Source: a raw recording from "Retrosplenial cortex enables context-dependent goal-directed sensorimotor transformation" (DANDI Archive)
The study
Thirsty head-fixed mice lick for water after a brief whisker deflection, rewarded only under one of two background noises, or after a tone, always rewarded. The authors image dorsal cortex to ask how context changes activity flow from sensation to movement. In some sessions a blue laser targets one cortical site per trial, exciting inhibitory neurons in VGAT-ChR2 mice or as a light-only control.

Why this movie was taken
One of many sessions, here a calcium-insensitive control (awake mouse PB198, tdTomato, line inferred, probably no ChR2). Brightness changes reflect blood, movement or stray light, not calcium. One widefield dF/F panel through the skull, no single cells: left hemisphere, anterior right, lateral up, midline along the bottom; top right corner outside the brain. Pixels 27.8 µm, enlarged 2x; 0.1 s per frame (5 raw frames averaged), lightly smoothed, each pixel's 25th percentile subtracted, no haemodynamic or motion correction. Four 5 s trials are joined, so the picture jumps at 5, 10 and 15 s. Brown noise (whisker rewarded). 0 s no stimulus; 5 s whisker, no lick response; 10 s tone, first lick about 10.6 s, water; 15 s no stimulus. Laser (timing uncertain): x 49%, y 46% in trials 1-2; control site just off the left edge in trials 3-4. Other movements are not listed.

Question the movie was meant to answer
Without a calcium signal, what brightness changes, if any, accompany laser, stimuli and licking, where and when?

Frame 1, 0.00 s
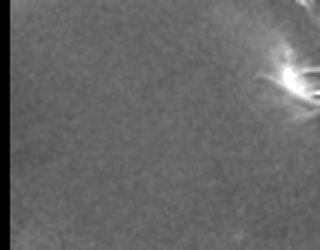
The dorsal cortex of an awake, thirsty mouse is viewed through the skull, from visual and retrosplenial areas at the back, through whisker and limb somatosensory cortex, to motor areas in front. In this task whisker input normally reaches barrel cortex within tens of milliseconds, and activity then spreads to motor cortex and, if the mouse chooses, to licking. Here the cells carry tdTomato, which does not report calcium, so spiking cannot brighten the image directly. What can change it is haemoglobin: active tissue draws in blood over about a second, altering how much light is absorbed. Movement and leaked light can also do so. The session therefore tests how much of a "response" is not neuronal calcium at all.

At the start of this no-stimulus trial, most of the cortex sits near its baseline, almost even from posterior to mid-hemisphere, including the laser target near the centre. The exception is an intense patch with sharp streaks at the frontal edge, beside the non-brain corner. It is too fine-edged for a diffuse blood-volume change. Probably stray light or shifting hair, tissue or implant edge there is exaggerated by a dim baseline; a laser contribution cannot be excluded yet.

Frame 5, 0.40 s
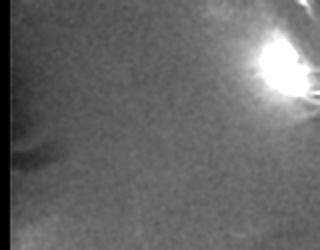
The mouse probably moved here, although no stimulus was given. For the first 0.2 s the cortex stays near baseline while the frontal patch fades. At 0.3 s that patch weakens further and its anterior edge darkens, while the posterior-medial corner brightens. By 0.4 s a saturated glow covers the frontal edge, the posterior-medial corner has faded again and the posterior margin is dark.

Blood flow cannot explain a rise this large in about 0.1 s, since vessels dilate over roughly a second, and tdTomato cannot report spiking. Opposite changes at opposite edges fit a small head, brain or tissue shift under uneven illumination, perhaps with facial skin or fur catching light in front; which part moved is not visible.

The laser target in mid-hemisphere stays flat, so there is no sign of direct laser light or a local vascular response there, though stray laser light reaching the frontal edge remains possible. In a calcium-indicator mouse, the frontal glow could pass for motor-cortex activation.

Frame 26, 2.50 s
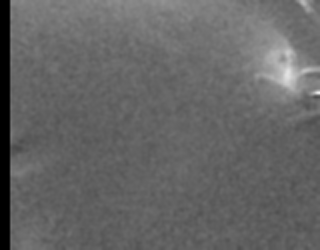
The laser probably adds light to the cortex while the mouse settles from one movement toward the next. From 1.0 to about 2.0 s a diffuse patch around the laser target, roughly 1.5–2 mm wide, sits about 0.3% brighter than its surroundings. It appears within 0.1 s and is gone by 2.1–2.2 s. Blood would build up more slowly and outlast the light, so direct light fits better, perhaps blue light exciting tdTomato or scattering through the skull. No local darkening follows by 2.5 s, so a focal vascular response is not evident.

The frontal glow stays saturated to 0.8 s and spreads laterally along the cortical edge, then shrinks by 1.1 s to a wedge bordered by paired bright and dark streaks, the mark of an edge displaced from its baseline position. The streaks stay almost in place until 2.2 s and largely collapse by 2.5 s. The posterior margin recovers from 0.5 to 1.4 s, as expected if the same movement had darkened it.

A broader brightening peaks at 1.1 s and is gone by 1.8 s; blood, movement or lighting could cause it. At 2.3 s the whole hemisphere brightens evenly by about 0.6% for a single 0.1 s step, which is too brief for blood and probably reflects lighting or movement.

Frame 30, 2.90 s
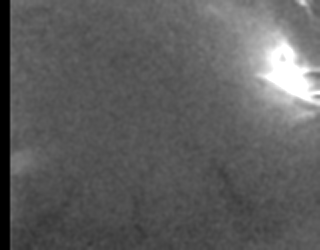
The mouse probably makes another spontaneous movement, since no stimulus was given. The frontal edge jumps from a faint glow to saturation between 2.5 and 2.6 s, holds to 2.8 s and only begins to shrink at 2.9 s. The posterior-medial corner darkens at 2.6 s, brightens with the posterior margin by 2.8 s, then darkens again. Vessels cannot change tone that fast, and the return of the glow to the same place suggests the same tissue or implant edge catching light again.

At 2.9 s, fine dark lines appear in medial cortex, shaped like surface vessels, while the whole hemisphere dims, by about 1% medially. Lines and dimming both arrive in a single 0.1 s step. More blood in these vessels would absorb more light, but not that quickly, so a slight brain shift, tilt or change of focus that exposes their outlines is likelier. Any blood response to the 2.6 s movement could at most be beginning. The laser target stays level with its surroundings, as it has since the patch there faded at about 2.1 s, so this burst again looks like movement.

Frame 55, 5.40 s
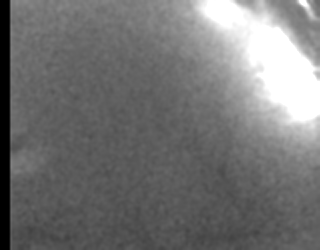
The cortex brightens slowly after the mouse's movement, then part of that gain is lost abruptly. From 2.9 to about 3.6 s the frontal glow shrinks and the dark medial vessel lines fade, while the wider hemisphere lightens smoothly by about 1.5%, peaking near 4.4 s. So gradual and broad a rise could be blood draining after movement. However, the cortex drops by about 0.4% in one 0.1 s step at 4.6 s, so posture or illumination drift must contribute, and blood cannot be singled out.

The recording then jumps to the whisker trial. Around the deflection, the cortex is slightly darker medially and the frontal patch already larger, and it grows over about 0.3 s into a saturated band covering the frontal and frontolateral edge. Barrel cortex shows no distinct focal change, as in earlier tdTomato mice given a brief whisker stimulus (PMC8285666). The mouse gives no lick response, so the band probably reflects whisking, facial movement or a small body shift. However, a similar glow came 0.4 s into the no-stimulus trial, so it is not specific to the whisker stimulus. The bright patch seen at the laser target in the first trial is absent at this moment, so scattered laser light is an unlikely source.

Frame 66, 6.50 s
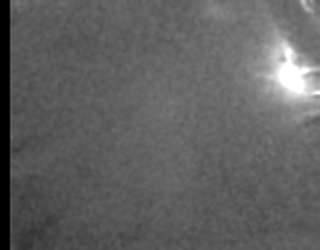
The tissue causing the frontal glow is probably returning gradually toward its earlier position as the mouse relaxes after a movement. The band along the frontal edge stays saturated to 5.6 s, then retreats steadily, its frontolateral part fading first, until a small core with sharp streaks remains at 6.5 s. This return takes about a second, slow enough for blood flow alone, but the fine streaks still point to a moving edge.

From about 6.1 s the cortex around the laser target brightens by roughly 0.4% relative to its surroundings and stays so at 6.5 s. The same diffuse patch appeared 1.0 s into the first trial, so it is probably laser light again rather than a whisker response, and barrel cortex beside it shows no focal change of its own.

Elsewhere the cortex changes weakly. Lateral cortex begins to lose brightness after about 6.2 s, and the lateral, posterior and posterior-medial cortex then dim by about 1% or more in the last 0.1 s. That final step is too fast for blood and suggests the start of another movement. No focal darkening marks barrel cortex, where a whisker-evoked vascular response might be expected by now.

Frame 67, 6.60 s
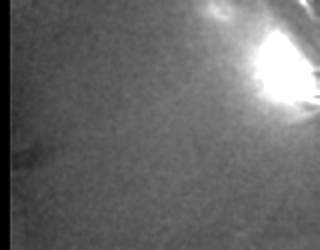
The mouse probably moves again, about 1.6 s after the whisker deflection, cutting short the relaxation described before. In a single 0.1 s step the small frontal core grows into a large saturated patch, and a separate spot lights up on the frontolateral edge. A smooth halo spreads from both into neighbouring frontal cortex, probably light scattered through skull and tissue.

The far end of the hemisphere changes in the same step: the posterior-medial corner lightens slightly while a dark patch forms further up the posterior margin and the posterolateral edge dims. Such rearrangement at opposite edges fits a small shift of head or tissue, and it is too fast for blood flow. It also suggests that the corner darkening at 6.5 s was movement rather than blood.

The no-stimulus trial's bursts began near 0.4 and 2.6 s, so this one shows no fixed timing, weakening a shared trial event as its cause. The diffuse patch at the laser target is still brighter than its surroundings, but it began half a second earlier, so laser onset does not explain the burst. Barrel cortex shows no focal change.

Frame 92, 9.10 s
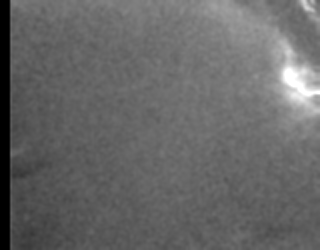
The mouse probably finishes its movement and then holds still, while a slower change continues in the cortex. The frontal glow peaks near 6.9 s as one saturated band reaching the frontolateral edge. The posterior margin flips from a dark patch to a bright spot between 6.8 and 7.0 s, again fitting a shift of head or tissue. The glow shrinks by 7.4 s and by 8.1 s is a hooked core, which changes little through 9.1 s, so the tissue or implant edge probably comes to rest.

The patch at the laser target is gone by about 7.0 s, although the frontal halo blurs its exact end. It thus lasted about as long as in the first trial and leaves no local dimming behind, as expected of added light rather than a vascular response.

With the edge steady, lateral and posterior cortex, brightest at 7.9–8.3 s, dim by 1–2% over the next 0.7 s or so, and the posterior margin darkens again. Extra haemoglobin after movement could explain this smooth decline, but slow posture or illumination drift remains possible. A brief, even brightening of the whole hemisphere at 8.2 s is too fast for blood. Barrel cortex shows no focal change, so nothing here points to a whisker-specific response.

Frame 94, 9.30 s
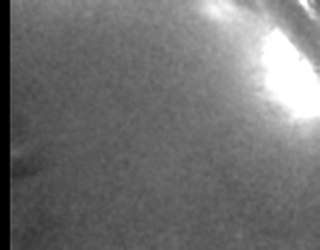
The mouse probably makes another spontaneous movement, 4.3 s after the whisker deflection and without a lick response. The hooked frontal core stays in place to 9.2 s, then swells into a large saturated patch by 9.3 s, with a separate spot on the frontolateral edge and a smooth halo over neighbouring frontal cortex. The 6.6 s burst had nearly the same layout, so the same tissue, fur or implant edge probably catches light each time. The jump is far too fast for vessels.

The far end of the hemisphere changes less this time: the dark patch already on the posterior margin persists, and only a faint second one appears further lateral. That favours a local movement of skin or tissue in front, though a small head shift remains possible.

Just before the burst, at 9.2 s, medial and posterior cortex dim slightly further, continuing the earlier decline that blood or drift could explain. Barrel cortex and the laser target show no focal change.

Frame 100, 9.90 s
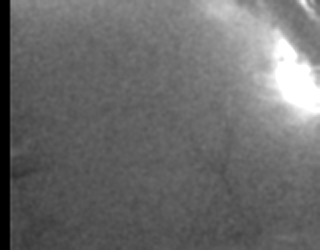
The mouse's movement peaks and then relaxes, and a vessel outline emerges on the cortical surface behind it. The frontal glow is largest at 9.4–9.5 s, when it nearly joins the frontolateral spot, then both shrink steadily to 9.9 s, as if the displaced tissue or fur is returning to place.

As the glow recedes, a thin, dark, branching line emerges in anteromedial cortex, faint at 9.6 s and clearer by 9.8–9.9 s, shaped like a surface vessel. Its delay behind the movement would allow extra haemoglobin in a filling vessel. However, the same vessel darkened at 2.9 s within a single 0.1 s step, which blood cannot do. Here too the line is darkest at 9.8 s, when the posterior-medial corner is also darkest, and both ease by 9.9 s. The line has no clear bright partner, so a purely sideways shift fits poorly, but a slight tilt, change of focus or change of lighting would expose it without one. Movement is therefore at least as likely as blood.

Barrel cortex and the laser target show no focal change.

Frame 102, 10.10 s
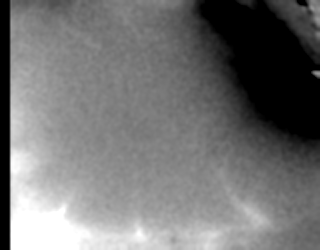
The mouse probably makes a fast orienting or startle-like movement just after the tone, about half a second before its first lick. In other mice sounds evoke uninstructed movements, the fastest within 50 ms (PMC9905016). The recording jumps to the tone trial at 10.0 s, so the sudden loss of the frontal glow is not physiology. The frontal cortex starts near baseline there, with only paired streaks at its edge. By 10.1 s the posterior-medial corner saturates, the midline margin brightens and the whole frontolateral edge turns black, the reverse of earlier bursts.

Blood cannot do this in 0.1 s, but a head or tissue shift in a different direction could. The laser's control site now lies just beyond the posterior edge, but in the two earlier trials laser light appeared only about 1 s after the trial began, so it probably plays no part yet, and added light could not darken the front.

A bright vessel-shaped line appears in anteromedial cortex, overlapping and extending the dark line at 9.9 s. With no clear dark partner, it suggests that tilt, focus or lighting changes how the vessel stands out, rather than a simple sideways shift. Mid-hemisphere lightens broadly, with no focal response.

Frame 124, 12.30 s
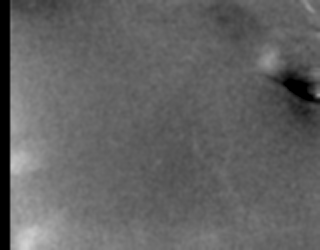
The mouse probably holds a strained posture through its first lick at about 10.6 s, then moves back and forth as it relaxes. By 10.5 s the black zone along the frontolateral edge has spread along the whole lateral margin, while the posterior-medial corner and midline stay saturated. The reversal began before the first lick, so licking did not start it, though tongue, jaw and body movements with drinking may sustain it.

The posterior margin loses much of its glow in one 0.1 s step at 10.6 s. The lateral darkness eases at 10.7–10.8 s and then deepens again, with the posterior-medial glow shrinking and regrowing alongside it until 10.9 s, as one tilt would produce. From 11.0 s they part: the glow shrinks while the darkness still deepens to 11.2 s, so a second movement or altered lighting probably joins in. Both collapse by 11.4 s, too quickly for blood alone.

The front then alternates: dark again at 11.6–11.7 s, bright frontal and frontolateral spots at 11.8–11.9 s, a black patch at 12.0–12.2 s and a hooked dark streak by 12.3 s. Drinking could drive such repeated shifts, but licks after the first are not listed. A faint, broad dimming persists in medial mid-hemisphere, where movement-related blood volume or drift could explain it. No focal licking or tone response stands out.

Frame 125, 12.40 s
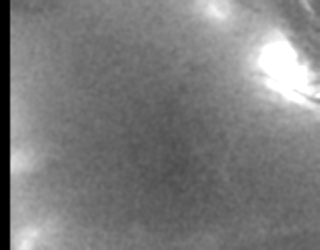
The mouse probably makes another movement, 2.4 s after the tone and about 1.8 s after its first lick. Drinking could drive it, but licks after the first are not listed. In 0.1 s the dark frontal streak flips to a saturated glow, a separate frontolateral spot lights up, and a halo spreads into neighbouring frontal cortex. This layout matches the 6.6 and 9.3 s bursts, so the same tissue, fur or implant edge has probably moved back toward the light, a direction opposite to the shift after the tone.

The posterior-medial glow rises only slightly, which favours a local frontal movement over a whole-head tilt. The laser's control site lies beyond the opposite, posterior edge, so scattered laser light is an unlikely source.

The broad medial mid-hemisphere dimming persists and looks slightly deeper, but only because the cortex around it brightens; its own level is unchanged. Blood volume raised by the preceding movements could explain its persistence, as could drift. Without a calcium reporter, this frontal burst cannot be lick-related spiking.

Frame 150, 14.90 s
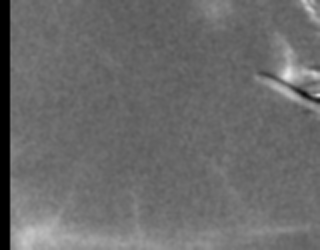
The mouse probably finishes a movement and settles, while blood in medial cortex may return slowly toward its resting state. The frontal glow peaks at 12.7–13.0 s, merging with the frontolateral spot and casting a halo over lateral cortex, then shrinks by 13.6 s. It stays bright to about 14.2 s and then fades. At 14.8 s the mouse probably rocks briefly: for one 0.1 s step the frontal edge turns dark and the posterior-medial corner and midline brighten. By 14.9 s a paired dark and bright streak remains where an edge rests displaced.

The medial mid-hemisphere dimming is deepest near 12.6–12.8 s and recovers gradually by about 14.5 s. Losing scattered light would darken this cortex, so its recovery could be movement-related blood volume draining away, though drift remains possible.

Fine bright lines in medial cortex, clear from 13.2 s, run toward a brightening midline, like veins draining into the sagittal sinus. They brighten sharply together at 14.8 s and fall back within 0.1 s, in step with the rocking. Less blood or altered oxygenation could not do that, so a sustained small tilt, change of focus or altered lighting probably shows them here. No focal response to licking or the laser stands out.

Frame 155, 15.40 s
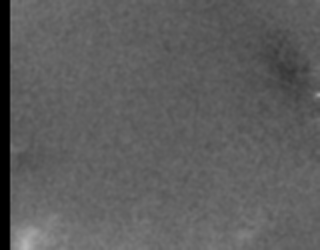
The mouse probably makes a brief back-and-forth movement at the start of this no-stimulus trial. The recording jumps at 15.0 s, so the switch from frontal streaks to a black frontal patch is not physiology. Within the trial, that patch nearly clears by 15.1 s. At 15.2 s the posterior margin darkens, the posterior-medial corner loses its glow and the hemisphere dims slightly. The frontal edge darkens again at 15.3 s as the posterior margin recovers, and by 15.4 s the corner glows again.

These partly alternating changes at opposite ends fit a small rocking of head or tissue, and they are too fast for blood. Added laser light from beyond the posterior edge cannot explain the dimming there, and in the first two trials laser light appeared only about 1 s into the trial.

At 15.0 s the cortex shows a weaker version of the post-tone pattern without a tone, so that pattern is not tone-specific. The bright midline line also fades within about 0.2 s, as expected if displacement, tilt or lighting rather than venous blood makes it stand out.

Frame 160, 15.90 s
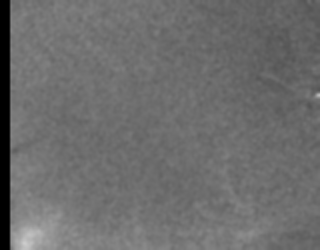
The mouse probably settles after the rocking movement, and the cortex brightens slowly as it does. The dark frontal patch fades over about half a second rather than flipping, and the hemisphere lightens smoothly by about 0.5%, most clearly in posterior and lateral cortex. Blood draining after movement could produce so broad a change, but posture or illumination drift, or the relaxing edge itself, fits equally well.

Some tissue apparently rests slightly displaced. From 15.6 s a fine bright line beside a darker one persists at the frontal edge, and the diffuse dark patch on the posterior margin gives way to a thin dark line. A faint bright vessel-shaped line also appears in anteromedial cortex by 15.9 s, where lines emerged after earlier movements, so displacement is its likelier cause.

The posterior-medial glow stays, dipping briefly at 15.8 s. Laser light in the first two trials appeared only about 1 s into the trial, so stray light from the control site probably does not explain a glow already present here. Barrel cortex shows no focal change in this trial without a stimulus.

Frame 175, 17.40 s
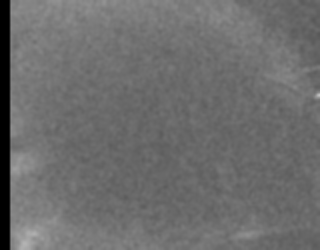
The mouse probably makes another spontaneous rocking movement, with no stimulus to prompt it, after only a short pause. At 16.2 s the frontal edge is dark while the posterior-medial corner and a spot on the posterior margin glow. The pattern then flips back and forth every 0.1 s: the front is bright at 16.3 s, dark at 16.4 s and bright again at 16.5 s, with the posterior end doing the opposite. The frontal glow then holds to about 17.3 s, and by 17.4 s it has nearly gone as the posterior glow returns. This seesaw fits a quick tilt or shift of head or tissue, repeated about five times a second.

The posterior glow falls from 16.3 s and stays low until about 16.9 s, the second in which laser light would be expected if the timing of the first two trials holds, so no steady stray light from the control site is evident.

The whole hemisphere also dims by about 1% between 16.2 and 16.7 s, then recovers, ending in an even, single-step brightening at 17.2 s. Extra haemoglobin could contribute, but half of the drop occurs within 0.1 s and tracks the posterior reversal, so movement or changed illumination is likelier. Barrel cortex shows no focal change.

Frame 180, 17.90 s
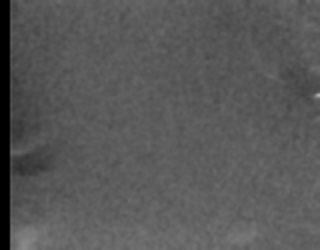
The mouse probably makes another quick rocking movement, again with no stimulus. The cortex is still quiet at 17.5 s, but by 17.6 s the frontal edge turns black beside a thin bright line, as a displaced edge would, while the posterior margin brightens slightly. The posterior margin loses that brightness at 17.7 s while the front is still black. By 17.8 s the front has largely recovered and the posterior margin is dark. The two ends therefore do not switch together, so the single rigid tilt I favoured at 17.4 s is too simple; separate skin, tissue or head motions probably combine.

The hemisphere dims over about 0.3 s and stays dim at 17.9 s, although the posterior margin is already recovering. The onset is too fast for blood alone, but haemoglobin could help sustain it, as could a held posture or lower illumination. The midline line and posterior-medial glow fade and partly return within 0.2 s, favouring displacement over venous blood. Barrel cortex shows no focal change.

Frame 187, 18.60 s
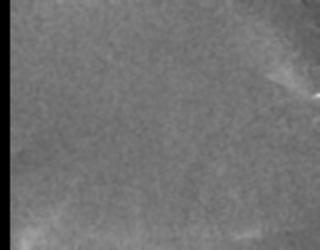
The mouse probably releases the posture it was holding at 17.9 s and shifts gently the other way. The dark patch on the frontal edge clears by 18.0 s, leaving a thin bright line, and from 18.2 to 18.5 s a soft glow fills in beside that line. This glow builds over about 0.3 s and stays below saturation, unlike the earlier bursts, so the same edge is probably moving more slowly or less far. By 18.6 s the line has blurred while the glow around it holds about steady.

The dim hemisphere stays dim to 18.2 s, then brightens broadly by about 1% to 18.5 s as the dark patch on the posterior margin disappears. That recovery is fast for blood draining and coincides with the edge changes, so a held posture or altered illumination now explains the sustained dimming better than the haemoglobin I allowed for at 17.9 s, though a small contribution remains possible.

The posterior-medial glow nearly vanishes at 18.1 s and returns by 18.4 s, again arguing against steady laser light. Barrel cortex shows no focal change.

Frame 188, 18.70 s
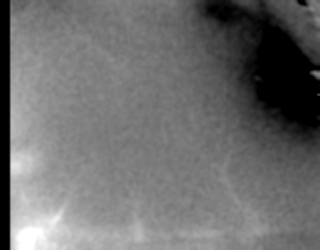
The mouse probably makes an abrupt, larger movement 3.7 s into this no-stimulus trial, ending the gentle shift described at 18.6 s. Within 0.1 s the weak frontal glow gives way to a black zone along the frontal and frontolateral edge, while the posterior-medial corner nearly saturates and a spot lights up on the posterior margin. Blood volume cannot change that fast. The darkness is sharp against the non-brain corner but fades gradually into frontal cortex, as if tissue or fur that normally scatters light into the cortex has moved away or become shaded.

Bright vessel-shaped lines appear in the same step, in anteromedial cortex and near the midline, so displacement or tilt again explains them better than draining blood. Laser light from the control site could not darken the front, and in the first two trials it was detectable for only about a second, ending near 2 s into the trial, so it is an unlikely source of the posterior glow.

This closely resembles the post-tone pattern at 10.1 s, now more than halfway there in extent without a tone or reward, so that pattern probably reflects a movement the mouse also makes spontaneously. Barrel cortex shows no focal change.

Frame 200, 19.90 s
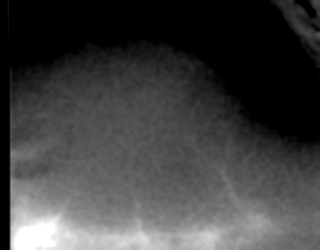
The mouse probably carries its abrupt movement into a strained posture, holds it for most of the remaining second and begins to release it at the very end of this no-stimulus trial. By 18.9 s the frontal black zone has lengthened along the frontolateral edge and a second has opened posterolaterally. By 19.1 s they join along the whole lateral margin, while the posterior-medial glow spreads along the midline. This spread is too fast for blood and fits tissue or head displacement.

The remaining hemisphere dims in two ways. Around barrel cortex brightness drops by about 0.9% in one 0.1 s step at 19.1 s, as the shadow closes over the lateral margin, which must be movement or lighting. From 19.1 to 19.8 s, with the lateral shadow changing little, it falls more slowly by about another 1%. Movement-related blood volume fits that later decline, but creeping posture or falling illumination could also explain it. The posterior-medial glow shrinks sharply after 19.7 s, posterior streaks shift, and at 19.9 s the lateral shadow recedes by about a fifth.

The post-tone sequence, including its lateral spread, thus recurs at least as strongly with no tone or listed reward, so neither is required. Lateral cortex, probably including part of barrel cortex, is too dark to judge for focal responses.

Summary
In the task, whisker or tone input normally engages sensory and then motor cortex before licking. Here, tdTomato cannot report that spiking, so the signal comes from haemoglobin, movement and light. The mouse probably moved repeatedly, with or without stimuli. One pattern, a saturated frontal glow, arose within about 0.1–0.2 s in the no-stimulus trial (0.4, 2.6 s), the unlicked whisker trial (6.6, 9.3 s) and after the first lick (12.4 s). The opposite pattern, a black frontolateral edge with a bright posterior-medial corner, followed the tone at 10.1 s, before the lick, and spread along the lateral margin by 10.5 s. It returned without a stimulus from 18.7 s, covering the whole lateral margin by 19.1 s. At 16.2–16.5 s the two ends alternated every 0.1 s. All are too fast for vessels and fit displaced tissue, fur or head. A much weaker patch, about 0.3–0.4%, marked the laser target for about a second in both on-target trials. Slower changes (2.9–4.4, 8.3–9.1, 12.8–14.5, 19.1–19.8 s) could include movement-related blood volume, but posture or illumination drift remain possible.

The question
The movie answers this partly. Large brightness changes clearly occur without a calcium signal, strongest at the frontal and lateral edges and posterior-medial corner. They accompany tone and licking in time (10.1–12.4 s), but similar ones appear without stimuli (0.4, 2.6, 16.2, 18.7–19.9 s), so they are not specific to either. The laser does leave a mark: a diffuse patch, roughly 1.5–2 mm wide, around its target at 1.0–2.0 s and from about 6.1 to 7.0 s. It is absent in trials 3–4, when the laser aims off the cortex in view. Its abrupt onset, short life and lack of later darkening fit added light rather than blood. The whisker trial shows no focal barrel-cortex change (5.0–6.5 s), as in earlier tdTomato mice (PMC8285666). Four trials and no movement record prevent assigning causes or excluding small responses that averaging would reveal.

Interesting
1. Two opposite, recurring patterns (6.6, 9.3 and 12.4 s; 10.1 and 18.7–19.9 s) may reflect a small repertoire of movements. One may be a startle-like or postural action that the tone can trigger: in another control mouse the same opposite pattern follows tones within 0.1–0.2 s, once without a lick. Confidence is moderate for movement and low for which kind. Face and body video, aligned with many trials, would test it.

2. Medial mid-hemisphere dims relative to its surroundings, most at 12.6–12.8 s, and recovers by about 14.5 s. Drinking or movement may raise blood volume there. Confidence is low, because other broad dimming (2.9, 16.2–16.7, 19.1 s) began too abruptly for blood. Motion-corrected reflectance imaging at a haemoglobin isosbestic wavelength would test it.

3. A vessel-shaped line in anteromedial cortex is dark at 2.9 and 9.9 s and bright at 10.1, 14.8 and 19.9 s. It mostly changes in step with the posterior-medial glow, sometimes within 0.1 s, and without a clear partner line, so tilt, focus or lighting probably alters its contrast as the mouse moves, although blood content could contribute. Confidence in movement is moderate. Registering vessel positions in raw frames, or two-photon imaging of vessel position and diameter, would separate these.

